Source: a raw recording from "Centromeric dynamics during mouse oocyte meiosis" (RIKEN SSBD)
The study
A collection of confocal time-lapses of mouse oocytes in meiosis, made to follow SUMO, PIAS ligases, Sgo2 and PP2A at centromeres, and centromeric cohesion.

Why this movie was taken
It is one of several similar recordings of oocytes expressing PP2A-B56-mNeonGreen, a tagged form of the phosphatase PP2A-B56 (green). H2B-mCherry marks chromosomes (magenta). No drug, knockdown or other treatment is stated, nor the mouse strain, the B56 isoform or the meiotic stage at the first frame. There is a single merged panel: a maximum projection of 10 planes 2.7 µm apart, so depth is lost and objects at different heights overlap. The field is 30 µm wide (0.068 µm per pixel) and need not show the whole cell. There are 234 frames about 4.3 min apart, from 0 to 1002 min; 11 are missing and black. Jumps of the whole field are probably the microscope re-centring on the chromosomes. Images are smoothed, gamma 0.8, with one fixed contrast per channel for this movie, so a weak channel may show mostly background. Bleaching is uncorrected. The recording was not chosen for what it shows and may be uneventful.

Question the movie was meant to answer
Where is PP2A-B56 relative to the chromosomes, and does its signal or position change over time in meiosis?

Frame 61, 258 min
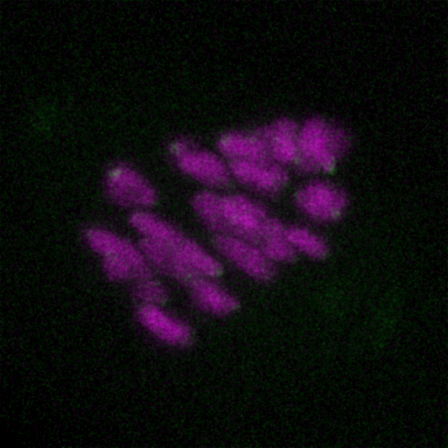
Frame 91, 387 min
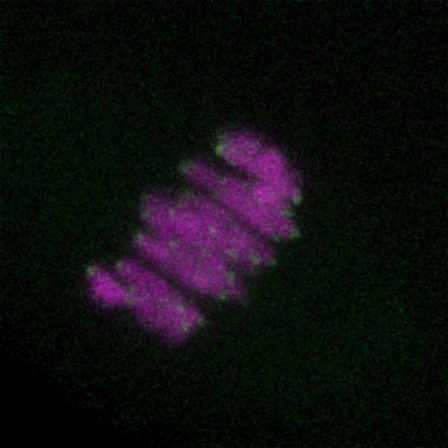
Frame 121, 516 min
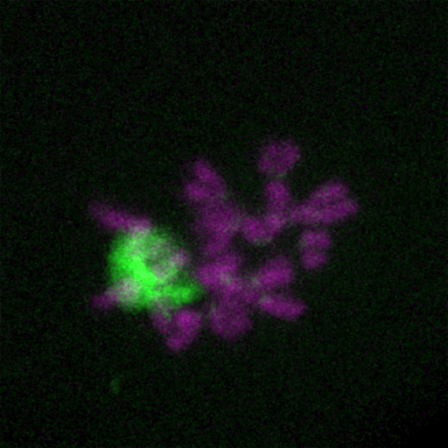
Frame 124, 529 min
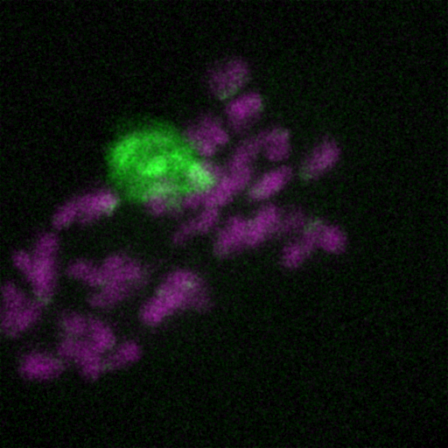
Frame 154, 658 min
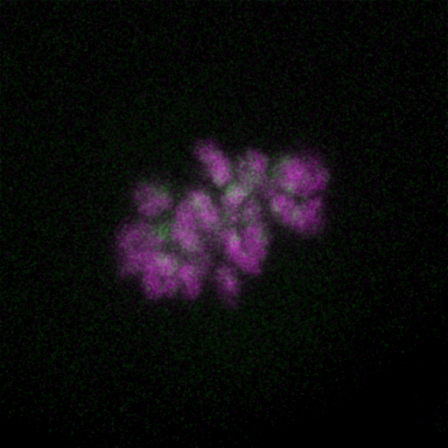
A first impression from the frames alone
Discrete PP2A-B56 puncta assemble across the anaphase I midzone within about one frame. Seen: at 456 min the midzone holds many separate puncta in an oblique band between the sets, not a continuous bar. The notes count about 25, appearing between a haze at 447 min and 452 min. Inference: each may be an antiparallel microtubule bundle. The count is near the 20 homologue pairs, so bundles could form one per separating pair, though the projection makes the count rough. Established: in mitotic cells PP2A-B56 binds KIF4A on the central spindle. The jump to very bright signal implies rapid dephosphorylation-driven binding.

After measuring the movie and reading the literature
PP2A-B56 dots mark the midzone in anaphase I
In all four mouse eggs examined, a tagged phosphatase gathered as about twenty separate dots between the parting chromosomes, roughly nine minutes after they began to part, and the dots then merged into one bright body.

Not testable here: no microtubule, PRC1 or KIF4A marker was imaged, so where the dots bind and what recruits them is inference.

At anaphase I a mouse oocyte pulls its homologous chromosomes apart and builds a central spindle between them, which becomes the midbody of the first polar body. In this movie PP2A-B56-mNeonGreen sits on small centromeric spots until the homologues part. The sets go from 5.6 to 17.7 µm apart between frames 104 and 105. In frame 105 only a faint green haze lies between them; in frame 106 an oblique band of separate dots fills the midzone. Summed midzone signal rises about threefold, and spots go from 0-1 to between 8 and 27 depending on threshold. The band is nearly solid by frame 108 and saturated by frame 113. The first reader's dots are real, but appear one frame earlier than stated, and the very bright signal comes with compaction half an hour later.

The event occurs in 4 of 4 oocytes. With one fixed threshold, off-chromatin spots peak at 27, 24, 19 and 23, and first reach five exactly two frames after anaphase onset in each. In metaphase II the median is 0 and the maximum 1 in all four; metaphase I is equally empty in three, while L10 has a few cytoplasmic spots. L4, nearly edge-on, shows a thin beaded bar; tilted L10 and L13 show dots across a disc. Projection can merge or overlap dots but cannot produce this timing.

The best explanation is binding to antiparallel overlaps of the central spindle, then compaction into the midbody (about 88%). KIF4A is a reasonable partner, from mitosis (Bastos 2014, cited in PMC7108865), but untested. One bundle per homologue pair is unproven (about 15%): the fixed-threshold peaks lie near 20, yet counts change two- to threefold with threshold and between oocytes, and in L4 the dots do not follow the chromosomes in a weak test. Rapid dephosphorylation cannot be separated from bundling at 4.3 min intervals.

The source paper was not found. The nearest paper opened, PMC7787666, shows B56 on the central spindle of C. elegans oocytes in anaphase I. New here is the mouse case, in four oocytes of one dataset: separate dots, a reproducible delay and merging into the midbody. It is a well-replicated but expected extension.

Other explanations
One dot per homologue pair: about 15%. For: with one fixed threshold the peak counts are 27, 24, 19 and 23 in the four oocytes, close to 20. Against: counts change two- to threefold with threshold (8-27 in L9) and the lenient regional counts run from 12-16 (L4) to 41-48 (L13); projection merges dots; in L4 the dots do not match either chromosome profile (r 0.25-0.28, surrogate p 0.51-0.68). That test is weak: the two sister sets matched each other in only one of two frames (p 0.004 and 0.30). 
Dephosphorylation-driven binding in one step: cannot tell, about 40%. Onset takes one to two frames, but bundling of microtubules would give the same timing, and brightness keeps rising for about 30 min in L9. 
Aggregates or vesicles of the fusion: about 5%. L10's cytoplasmic patches show that other green bodies exist, but the midplane array appears on cue in 4 of 4. 
Green left by centromeres or chromosome bridges: about 3%; dots carry no H2B and centromere spots travel with chromosomes. 
Noise, re-centring, projection or display artefact: below 1%, given a check.

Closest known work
Nearest opened: PMC7787666, C. elegans oocytes; B56-alpha (PPTR-1) is exclusively on the central spindle in anaphase I, dependent on the BUB-1 LxxIxE motif. Same: B56 at an oocyte anaphase I midzone. What is left as new: a mouse oocyte, separate dots, the two-frame delay and the merging into a midbody, in 4 oocytes. 
PMC7108865 (opened): cites Bastos 2014 for KIF4A-PP2A-B56 regulating the anaphase central spindle in mitosis. Differs: mitotic cells. 
PMC4274259 (Bastos 2014; title seen; could not be opened): the mitotic precedent. 
PMC12357305 (opened): review; proposes redirection of PP2A-B56 to KIF4A in anaphase; oocyte passages read concern centromeres and kinetochores. 
PMC7072534 (opened): mouse oocyte review; passages returned only speculate on PP2A substrates in anaphase I spindle elongation. 
PMC5268449 (opened): Kif4 in mouse oocytes; B56 not imaged in the passages read. 
PMC6398977 (opened): B56 isoforms in human cells; midzone terms hit only the reference list. 
PMC8500333, PMC6616649 (not opened; abstracts): PRC1 midzone bundles.

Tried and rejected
Automatic midzone mask failed in frame 106 and where background is clipped; discarded for hand-drawn regions with a synthetic noise null, whose noise scale is itself affected by clipping. Profile correlation in L4: no match, low power. Two-cluster separation unreliable in L13 frame 103 and edge-cut frames. Last literature search refused (quota). Fixed-threshold control with a chromatin mask kept; it misses dots overlying chromatin or outside the field.

